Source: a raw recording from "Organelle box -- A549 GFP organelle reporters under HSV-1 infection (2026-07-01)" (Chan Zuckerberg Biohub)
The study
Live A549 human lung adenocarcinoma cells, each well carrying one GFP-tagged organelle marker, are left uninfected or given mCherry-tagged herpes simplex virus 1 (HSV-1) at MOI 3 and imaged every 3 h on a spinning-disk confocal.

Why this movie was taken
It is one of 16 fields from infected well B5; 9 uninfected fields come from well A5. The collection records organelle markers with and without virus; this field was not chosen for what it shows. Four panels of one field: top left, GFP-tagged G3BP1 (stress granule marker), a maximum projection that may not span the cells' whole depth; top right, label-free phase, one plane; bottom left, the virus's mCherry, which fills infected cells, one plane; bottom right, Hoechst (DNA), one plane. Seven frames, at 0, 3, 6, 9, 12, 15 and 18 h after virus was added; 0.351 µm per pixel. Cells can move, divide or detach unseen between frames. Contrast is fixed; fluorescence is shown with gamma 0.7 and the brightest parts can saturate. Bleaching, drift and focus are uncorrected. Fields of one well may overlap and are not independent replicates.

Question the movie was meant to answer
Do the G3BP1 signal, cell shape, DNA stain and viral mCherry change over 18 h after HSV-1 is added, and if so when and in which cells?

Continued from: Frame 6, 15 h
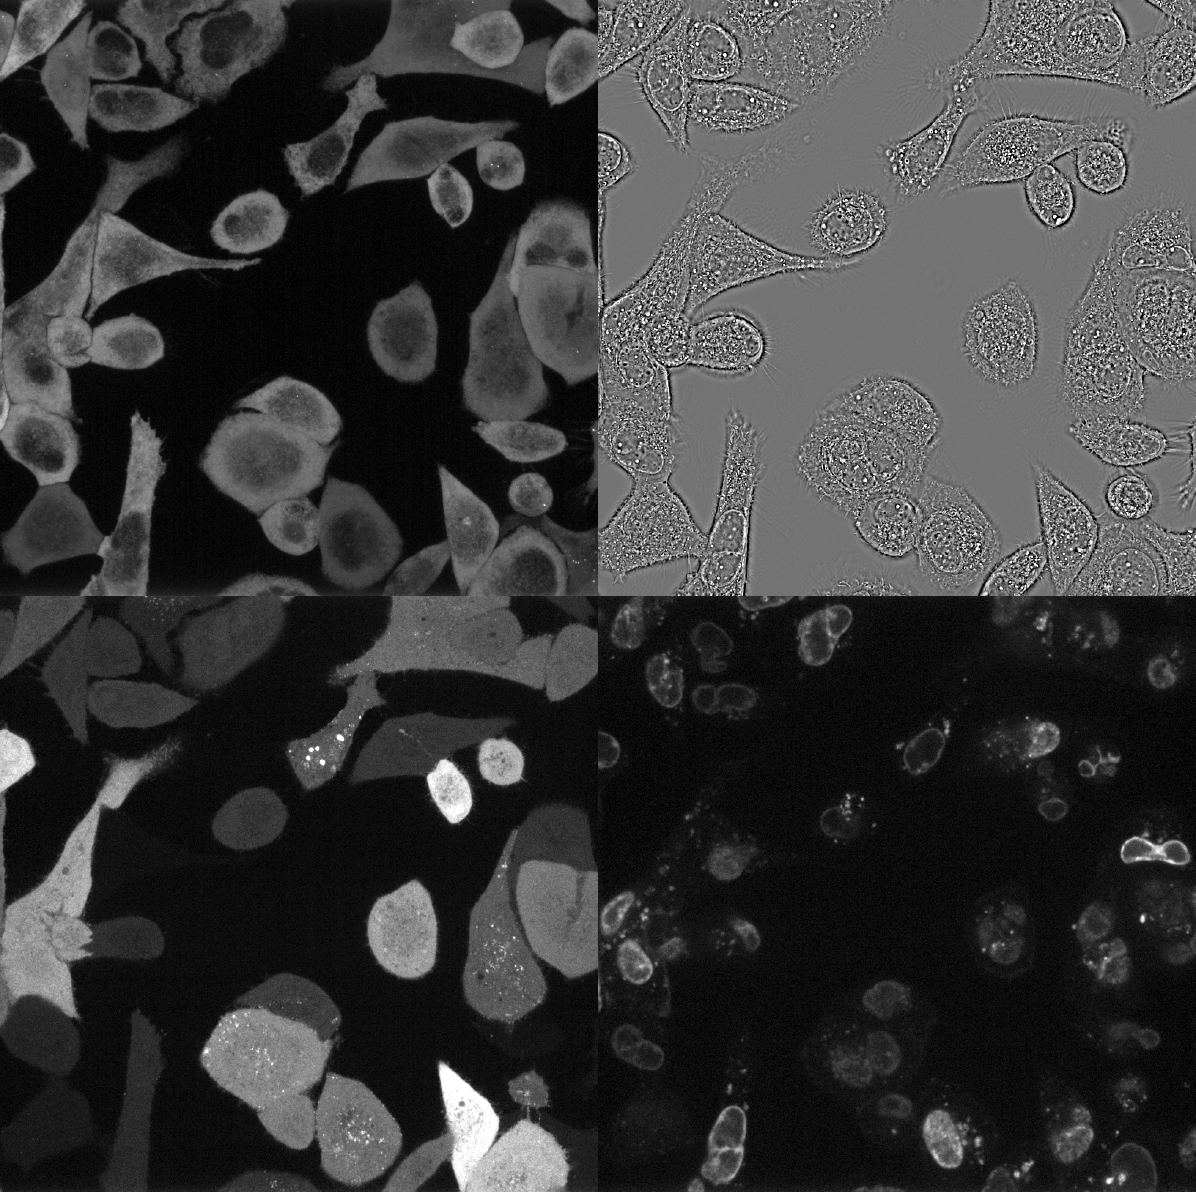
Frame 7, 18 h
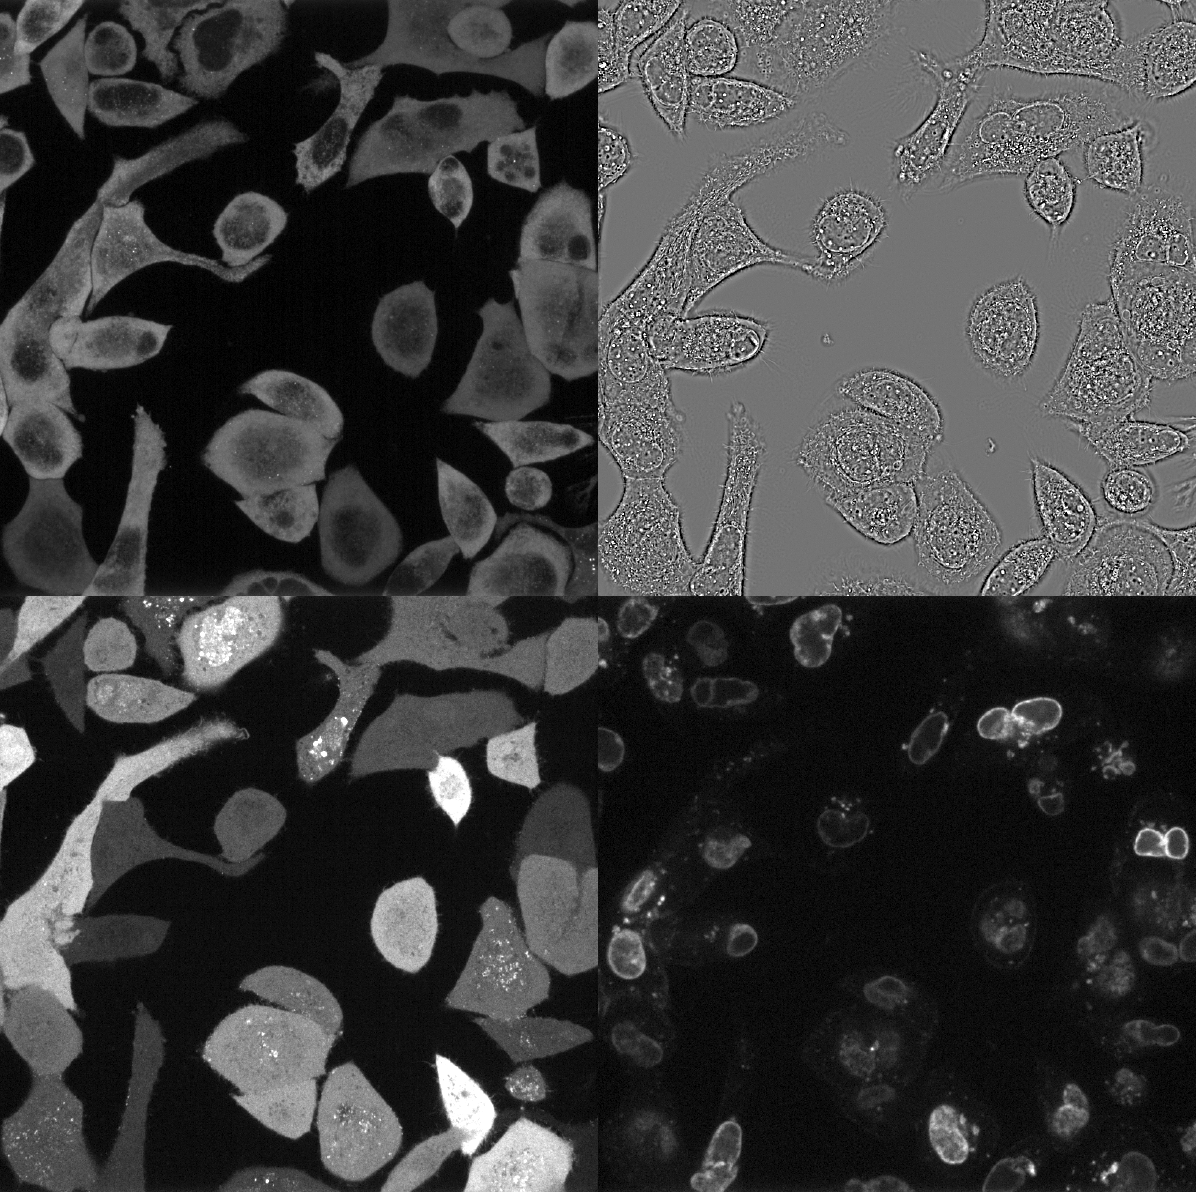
Infection has now reached the last clear holdouts, and the population is converging: the earliest expressers rise more slowly, although the brightest nears the limit of the display, so a true plateau cannot be judged. The triangular cell is now plainly mCherry-positive, yet fine G3BP1 puncta and small patches have returned over its nuclear region. Its earlier loss of puncta was therefore not lasting viral suppression; stress may be fluctuating there, or these may be a different assembly.

G3BP1 stays mostly diffuse across the field, with no general late granule wave, but a few positive cells carry puncta, including the cell at the lower right edge. The compact body in the brightest elongated cell has gone. Nuclear exclusion remains weak in many cells but not all: the large upper left cell, now strongly positive, still has a sharply dark nucleus, so high viral expression does not by itself redistribute G3BP1.

That large cell has brightened steeply and gained a cluster of mCherry dots. These overlie its nucleus, as do patches in the oval cell below, so nuclear protein assemblies now rival lysosomes as an explanation there.

A broad, respread cell at the upper right shows two sharply rimmed nuclei, whereas the triangular cell's chromatin still lacks a clear rim, consistent with its late start.

Infected cells remain adherent and motile: the left cluster's protrusion has lengthened and a rounded cell at the upper right has respread. Widespread lysis has not begun by 18 h.

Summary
HSV-1 replicates in the nucleus while it turns the cell's translation to its own use. G3BP1 reports one host defence: it condenses into stress granules when translation initiation stalls. At 0 h these A549 cells were spread in islands, with G3BP1 excluded from nuclei and no mCherry. By 3 h that exclusion was weakening, and by 6 h many cells had contracted, although only two clearly expressed viral mCherry. Uninfected fields did neither: their cells kept spreading and their nuclei stayed dark in G3BP1. Small G3BP1 puncta appeared by 6 h, mainly in mCherry-dark cells. Expression then spread unevenly, reaching about 60% of nuclei by 9 h, nearly every cell by 15 h and the last clear holdouts at 18 h. Genome dose probably sets part of this stagger, and progeny virus could account for late starters. G3BP1 formed few granules in positive cells, as expected if viral proteins restrain the PKR–eIF2α pathway, and puncta had faded by 15 h, though some returned at 18 h. From 9 h, Hoechst-stained DNA formed rims around dim nuclear interiors, probably because replication compartments displaced chromatin (PMC6832731). Some cells respread, and widespread lysis had not begun by 18 h.

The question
Yes, all four change, with different timing. mCherry is first plain at 6 h in two cells, widespread at 9 h and nearly universal by 15–18 h. Chromatin rims are clear in some positive cells from 9 h and commonest at 15–18 h, although the late triangular cell lacks one; two uninfected fields show none. Cell cover falls from about 70% of the field at 0–3 h to 47% at 9–12 h and barely recovers, while in the two uninfected fields it rises from about 60% to 85–89%. Contraction therefore goes with the infected well and precedes visible mCherry. G3BP1 over nuclei rises from 0.3 to about 0.8 of the nearby cytoplasm by 15–18 h, against 0.25–0.34 without virus, and total cell signal dims by about 30% while uninfected cells lose less than 15%, so bleaching alone is unlikely. Puncta are limited and variable: mainly in dark cells at 6–12 h, with some in positive cells up to 18 h. Controls come from one other well, so a well difference is not fully excluded.

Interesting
1. G3BP1 loses its sharp exclusion from nuclei, starting before mCherry is visible. HSV-1 may draw G3BP1 into the nucleus, where it was found with ICP0 and ICP4 in Vero cells (PMC11998503). In the triangular cell the signal over the nucleus doubled while nearby cytoplasm halved, but the large upper left cell kept a dark nucleus despite bright mCherry. Confidence is low to moderate, because rounded cells project cytoplasm over the nucleus. Single-plane stacks with ICP4 labelling and G3BP1 fractionation would test it.

2. Granules are not a simple on–off readout of infection. The triangular cell carried puncta at 6–12 h, lost nearly all by 15 h as mCherry first appeared, and regained fine puncta at 18 h when plainly positive; the brightest cell held one compact G3BP1 body at 12–15 h. Stress may fluctuate under incomplete viral restraint. Confidence is low, from single cells. Imaging every few minutes with a second granule marker and phospho-eIF2α staining would tell.

3. Chromatin rims do not track mCherry level: the weakly positive spike-shaped cell has one at 15 h, and a modestly positive upper right cell has two rimmed nuclei at 18 h, while a brighter cell of the lower central cluster keeps an evenly stained nucleus. Nuclear takeover and reporter accumulation may be separately paced. Confidence is moderate, limited by single-plane focus. ICP8 labelling and a viral polymerase inhibitor would test whether replication compartments make the rims.

